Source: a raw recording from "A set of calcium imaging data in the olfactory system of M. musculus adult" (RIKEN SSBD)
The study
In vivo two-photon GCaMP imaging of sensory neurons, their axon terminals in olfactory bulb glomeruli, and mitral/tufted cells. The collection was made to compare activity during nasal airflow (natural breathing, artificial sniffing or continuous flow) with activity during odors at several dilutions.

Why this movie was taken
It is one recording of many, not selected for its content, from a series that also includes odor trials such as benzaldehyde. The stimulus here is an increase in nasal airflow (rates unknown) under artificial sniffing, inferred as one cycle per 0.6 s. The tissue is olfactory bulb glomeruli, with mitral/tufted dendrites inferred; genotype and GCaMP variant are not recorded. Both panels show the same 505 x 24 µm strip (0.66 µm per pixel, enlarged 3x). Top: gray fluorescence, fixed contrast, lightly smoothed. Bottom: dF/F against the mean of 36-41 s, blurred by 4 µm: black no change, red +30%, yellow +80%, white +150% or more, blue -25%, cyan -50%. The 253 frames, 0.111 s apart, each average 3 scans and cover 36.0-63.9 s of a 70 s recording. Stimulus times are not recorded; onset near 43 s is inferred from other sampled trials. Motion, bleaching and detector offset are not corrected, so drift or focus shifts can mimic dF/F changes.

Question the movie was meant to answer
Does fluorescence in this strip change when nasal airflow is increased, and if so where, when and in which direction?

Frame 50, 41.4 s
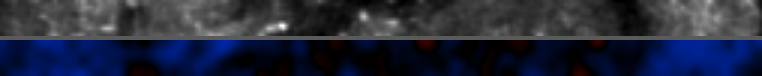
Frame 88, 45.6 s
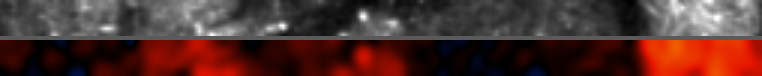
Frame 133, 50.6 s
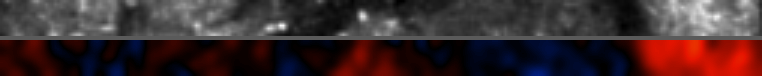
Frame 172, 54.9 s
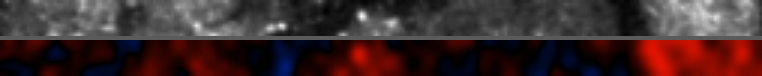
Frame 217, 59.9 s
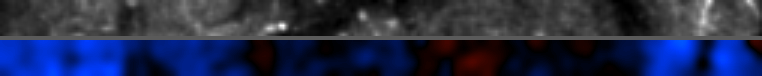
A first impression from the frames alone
The raised calcium floor fades while each sniff pulse keeps about the same height. Seen: after the abrupt rise, the low points fall from about 37% to 1-5% above reference over roughly 9 s. Pulses at the 0.6 s rhythm stay near 20 percentage points, and the kymograph shows the alternation persisting as the background declines. A uniform loss of gain should shrink both components. Inference: the glomerulus may subtract sustained airflow drive while still reporting each inhalation, through slow adaptation of sensory neurons, tonic presynaptic inhibition, or fading of a separate persistent dendritic current. Equal dF/F heights need not mean equal calcium steps, because GCaMP is nonlinear and its decay overlaps the pulses.

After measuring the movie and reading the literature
Airflow response fades faster than its sniff pulses
When nasal airflow was raised, calcium in one smell-processing glomerulus jumped and then sagged over about ten seconds while its sniff-by-sniff pulses shrank only about 16%, but a uniform loss of response seen through a saturating calcium sensor fits this as well as selective removal of the steady part.

The decisive tests (indicator calibration, nasal flow record, repeats, pharmacology) cannot be run on these files, so cause is untested. What is seen is narrower than the reader's account.

Raised nasal airflow drives the right glomerulus abruptly; the response then sags while calcium continues to pulse with the artificial sniff. The trough line falls from 36.8% to 1-6%, as reported. Pulses are about 30 points rather than 20 and shrink from 32.6 to 27.2. Late pulses are 0.84 of early ones (CI 0.74-0.94), while the floor keeps 0.41-0.58 of its elevation depending on what is called zero. The pulse outlasts the floor in 3 of 4 airflow-responsive regions; the fourth is inconclusive. Bleaching, motion and late clipping do not explain it.

Zero is arbitrary. The glomerulus already pulsed before the step, and afterwards it sat 27% below reference with 9-point pulses. A floor near reference does not mean that sustained drive was subtracted. When flow ends, both parts fall.

Does unequal fading require selective removal of the steady part? I fitted a decaying common gain, a decaying tonic drive with fixed pulses, and both, each passed through an indicator. In 4 of 4 airflow regions common gain fits as well as tonic subtraction, with lower BIC, because saturation hides part of the early pulse. The differences are tiny. Against common gain, it predicts somewhat too much pulse loss in the right glomerulus and clearly too small late pulses in another region, and a steep, weakly saturating indicator would make the true pulses nearly constant. Synthetic traces confirm that the observed ratio falls where the hypotheses overlap.

The benzaldehyde movie, one trial of the same strip, narrows the claim. Two of four excited regions lose floor faster than pulse; two do the reverse, including the same right glomerulus, which keeps its floor and loses 19% of its pulse. Neither single process reproduces that trial. Floor and pulse can thus move apart, but in no fixed direction, which argues against a general rule of subtracting steady drive while sparing inhalation pulses. Pulse losses are similar in most regions, but this is a lead from one trial each.

The nearest work opened already describes adapting, tonic and inhalation-linked parts of glomerular drive for odors, and pharmacology bearing on them. Respiratory patterning by airflow is also known. What remains is a measured airflow example in one trial. The likely source paper could not be read and may plot it. I would not rank this finding high.

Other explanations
1. A separate slow component adapts while the pulsed one is nearly spared (the reader's view). For: similar rmse; steep-indicator inversion; odor trial shows floor and pulse can move apart. Against: not needed for the airflow trace; fixed pulses predict a rise at n=1 (28.5 to 31.1 against data 32.6 to 27.9); 2 of 4 excited odor regions go the opposite way. About 30%.
2. Delivered flow itself decays. For: no flow record; all four airflow regions sag. Against: time constants of 1.8-3.0 s and asymptotes differ among the three regions fitted, though different transfer curves could do that. Not excluded; about 12%.
3. Bleaching, drift, focus or clipping. Against: checks. Under 3%.
4. Slow indicator decay. A linear filter with fixed kinetics attenuates a fixed rhythm equally throughout; changing tau from 0 to 0.5 s hardly alters the ratio. It cannot alone create unequal fading of a proportional decline, except for a small lag in the floor.

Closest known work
Nearest opened: PMC8059884 (passages read). Glutamate onto mitral/tufted dendrites during repeated odor inhalation shows inhalation-driven transients, adapting responses and tonic components, varying by glomerulus and odor. Same: tonic and pulsed parts across inhalations. Different: odor and glutamate, not airflow and calcium. Left as new: only the paired floor and pulse numbers for an airflow step in one trial.
PMC8578712 (passages read): GABA-B block raises transient size without changing dynamics; ionotropic block reduces slow adaptation. Bears on mechanism; no airflow step.
PMC6597857 (passages read): artificial inhalation at 0.25 Hz, minimal adaptation, clean-air responses rare.
PMC3027679 (passages read): nasal airflow imposes respiratory pattern on rat mitral/tufted cells.
PMC12506969 (passages read): airflow discrimination by mice and bulb interneuron calcium.
PMC7378796 (passages read): sniff-locking of sensory and projection neurons.
PMC4585128 (passages read): prolonged odor reduces glomerular responses, attributed to peripheral adaptation.
PMC6596515 and PMC2566846: requested, not available. Verhagen 2007 (adaptive filter by sniffing): seen only in reference lists, not opened; a close conceptual precedent.

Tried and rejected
Constant 20-point pulses: rejected.
Separate places for slow and pulsed parts: weak; tonic fall against late pulse amplitude r=0.34, pulse ratio against tonic fall r=-0.01.
Synthetic traces: gain cases gave pulse ratios 0.53-0.99, subtraction cases 0.82-1.57; the observed 0.84 lies in the overlap. The invented gain cases kept more floor than the data, so this shows ambiguity of the ratio only.
One power law between pulse and level: only approximate; exponent about 0.3 within the fading period against 0.6-1.2 in other periods.
General rule of floor loss with pulse sparing: rejected; 2 of 4 excited odor regions show the reverse.
Averaging and excerpting: the mean of 3 scans (0.111 s, about 5.4 frames per cycle) clips peaks equally throughout and adds scatter from sampling phase; sine fits agree with peak picking (33.6, 31.8, 27.9). The 36-41 s reference contains pulses and sets the zero, which exaggerates the floor's apparent fall to near nothing; unsubtracted offset and gray scaling also affect absolute dF/F and floor ratios, not the pulse ratio. Region averaging can mix processes with different dynamics.

